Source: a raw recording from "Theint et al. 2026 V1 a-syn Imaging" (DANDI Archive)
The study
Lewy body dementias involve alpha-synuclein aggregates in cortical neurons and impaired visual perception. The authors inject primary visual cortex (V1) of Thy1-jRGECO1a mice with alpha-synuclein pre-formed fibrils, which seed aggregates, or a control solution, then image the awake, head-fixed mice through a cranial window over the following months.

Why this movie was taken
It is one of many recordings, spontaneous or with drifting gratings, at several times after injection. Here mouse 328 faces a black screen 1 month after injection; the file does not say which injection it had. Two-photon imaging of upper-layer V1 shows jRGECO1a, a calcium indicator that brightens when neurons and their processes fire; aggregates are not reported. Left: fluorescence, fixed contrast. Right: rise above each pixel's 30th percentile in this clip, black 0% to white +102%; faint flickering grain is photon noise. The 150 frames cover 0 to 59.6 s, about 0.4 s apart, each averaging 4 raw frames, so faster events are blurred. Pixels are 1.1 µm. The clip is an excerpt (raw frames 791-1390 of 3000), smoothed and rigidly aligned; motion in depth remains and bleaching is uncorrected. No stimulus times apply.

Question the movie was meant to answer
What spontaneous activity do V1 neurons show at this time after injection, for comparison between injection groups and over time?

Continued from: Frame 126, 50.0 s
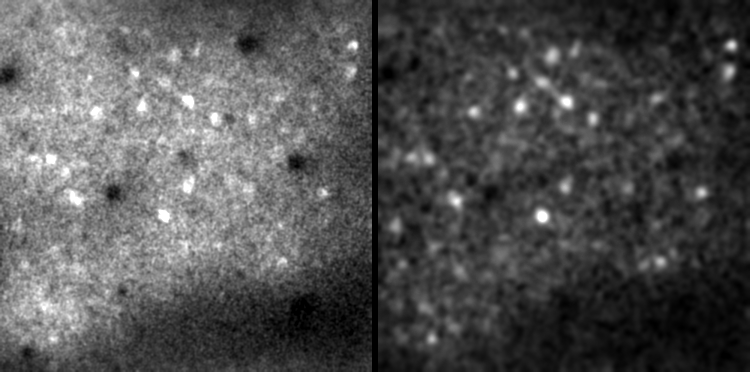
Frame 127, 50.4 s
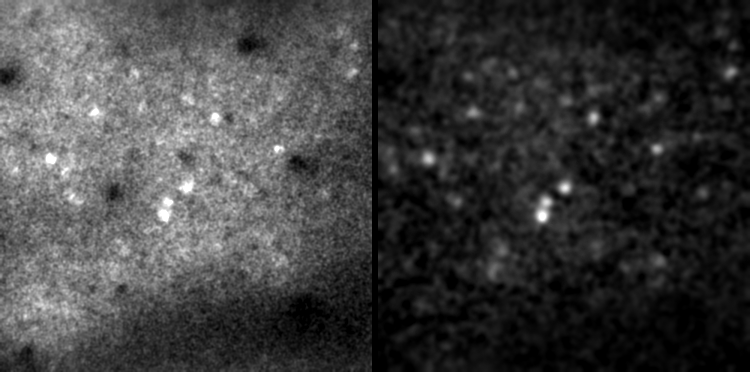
The fifth volley's renewed surge halves within one sample, leaving a few cells firing near the centre. The neuropil falls from nearly a third above baseline to about a seventh, so shared synaptic drive has weakened but probably not stopped. The upper-centre trio and its bridge are almost lost and the upper-right edge pair is reduced mainly to its lower member. The trio's outer members keep about a third of their signal, which calcium clearance readily explains if their spiking paused, and the tissue texture is steady, so no change of focus is needed.

Firing continues in the cell just below and left of centre, which stays bright. A compact neighbour now lights against its upper side while the cell just below the central vessel stands out more clearly as the neuropil falls. Seeing the touching pair as two distinct, rounded bodies at once strengthens the case for separate somata over a soma and its dendrite. Their co-activity could reflect shared local input. A cell beside the right-hand vessel also flares, so local bursts can start while the shared drive weakens.

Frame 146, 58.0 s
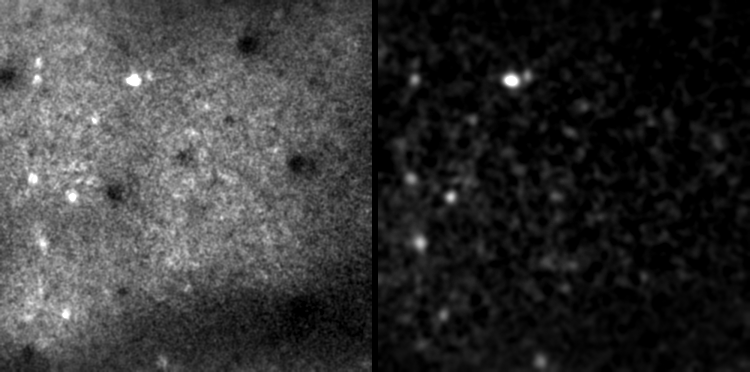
The network sustains its fifth volley until 52.0 s, then falls nearly silent and recovers only as sparse, local bursts. From 50.8 to 51.6 s the neuropil stays about a sixth above baseline, the upper-right edge pair is bright again and a line of spots returns in the upper centre. The cell just below and left of centre stays bright while its touching neighbour fades by 51.2 s, further evidence that they are separate somata. The volley has thus lasted close to four seconds, far longer than the earlier ones, probably through repeated rounds of excitation.

It ends abruptly: the neuropil is at baseline by 52.4 s, one sample after it was still raised, and by 52.8 s nearly all somata are near baseline too, so shared synaptic drive has probably stopped. A cell left of the left-central vessel is lit from 53.2 s and fires almost alone at 54.4 s. It is weaker at 55.6 s, when two close neighbours join, perhaps through local input, and near baseline in another lull at 56.8 s.

Now that cell is bright again, having resumed at 57.2 s, suggesting intermittent bursts, while an upper-left cell fires most strongly. Active cells lie mostly on the left with little neuropil rise, favouring local or cell-specific drive over another volley.

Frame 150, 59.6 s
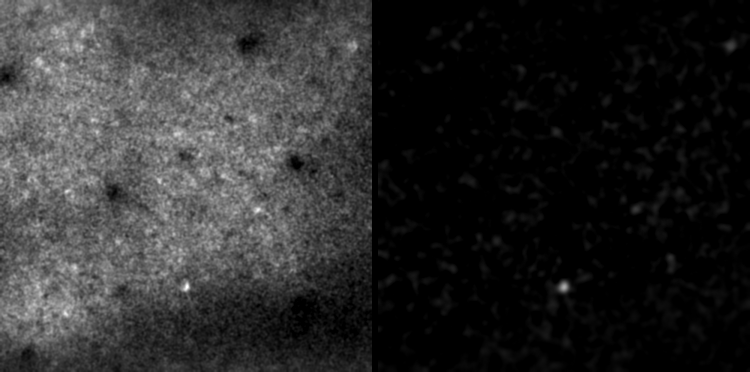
The network runs down into another quiet spell, with one cell firing nearly alone as the clip ends. The left-sided cells dim together by 58.4 s, most sharply the upper-left one, probably because their spiking stopped and calcium is being cleared. The upper-left cell then roughly halves or better in every sample, to baseline by 59.6 s, a smooth decay that needs no change of focus. At 58.8 s its close neighbour strengthens as it weakens, and the cell left of the left-central vessel gives way to one nearer the vessel; these are probably local handovers.

By 59.2 s only faint traces remain, and now neuropil and nearly all somata are near baseline, as expected if synaptic drive fell across the patch. One soma at the upper margin of the surface-vessel shadow, faintly raised at 59.2 s, is now bright, so a cell can apparently burst without shared drive.

Over this minute, sparse, shifting firing alternates with shared upswings and lulls. Most volleys last about a second, one nearly four. Tissue motion touches a few moments, mainly 9.6 s, the slow drift from about 10 to 16 s, and 18.4 s, and the unknown injection prevents any inference about alpha-synuclein.

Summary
Upper-layer pyramidal cells take calcium in through voltage-gated channels when they spike, and jRGECO1a brightens until it is cleared, halving in about 0.11 to 0.18 s in V1 of other Thy1-jRGECO1a mice (PMC6181368). The surrounding neuropil pools signals from dendrites and axons, including those of cells outside the plane, so it roughly tracks shared drive. On a black screen that drive probably comes from recurrent, residual thalamic and arousal-related input.

For most of the minute, small, changing sets of somata fired over low neuropil (0.0, 20.4, 23.2, 44.0, 48.0 s). This was interrupted by volleys in which neuropil rose by about a quarter to two-fifths and many somata lit together, starting at 16.0, 17.6, 29.6, 35.6 and 48.4 s; others raised mainly neuropil (9.2 s). The first four subsided within about a second, as expected if shared drive stopped and calcium was cleared. The fifth waxed and waned for nearly four seconds and ended abruptly by 52.4 s. Near-silent lulls came at 7.6, 31.6 to 32.0 and 38.8 s, and one soma fired almost alone at 59.6 s. Tissue motion is detectable at 9.6 s, as a slow drift from about 10 to 16 s, and at 18.4 s, but not at the later volleys.

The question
The movie answers the descriptive part partly. Spontaneous activity in this patch is sparse and shifting (0.0, 20.4, 23.2, 48.0 s), with irregular shared volleys (16.0, 17.6, 29.6, 35.6, 48.4 s) and lulls (7.6, 31.6, 38.8 s). Individual bursts and the existence of shared volleys are convincing. Exact membership is less so, because bright neuropil hides or lifts weak somata and small depth shifts remain possible. Sampling every 0.4 s hides firing order, and fluorescence gives no spike counts.

The comparison is not answered: this is one mouse, one time point and unknown injection. Nothing here can be called normal, hyperactive or alpha-synuclein-related.

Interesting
1. Soma and neuropil activity partly separate: neuropil rose with few strong somata at 9.2 s, whereas cells fired over baseline neuropil at 20.4 and 59.6 s. Shared input may often leave local cells below strong firing. Moderately sure; test with faster, multi-plane imaging plus pupil and running records.

2. The upper-centre trio and upper-right edge pair repeatedly lit together (17.6, 29.6, 35.6, 48.4, 50.0 s). The edge pair's upper cell also fired while the trio was quiet (5.2, 32.4, 39.2, 44.4 s), and the trio's members came and went separately (18.4, 49.6 s), so these are probably separate neurons sharing strong input, although the bridges could be shared or touching dendrites. Vessels and tissue texture did not alternate with them, which makes a plane returning to focus unlikely. Moderately sure; test with volumetric imaging, a calcium-insensitive second label and single-cell photostimulation.

3. Some positions recur while neighbours change: a cell near the lower-right vessel shadow is raised at 0.0, 17.6, 26.4 and 29.6 s, and one below the centre at 17.6, 26.4, 29.6, 35.6 and throughout 48.4 to 51.6 s. A few cells may be unusually excitable or strongly driven. Moderately sure they recur, unsure why; test by tracking depth-corrected somata across the full recording and sessions.

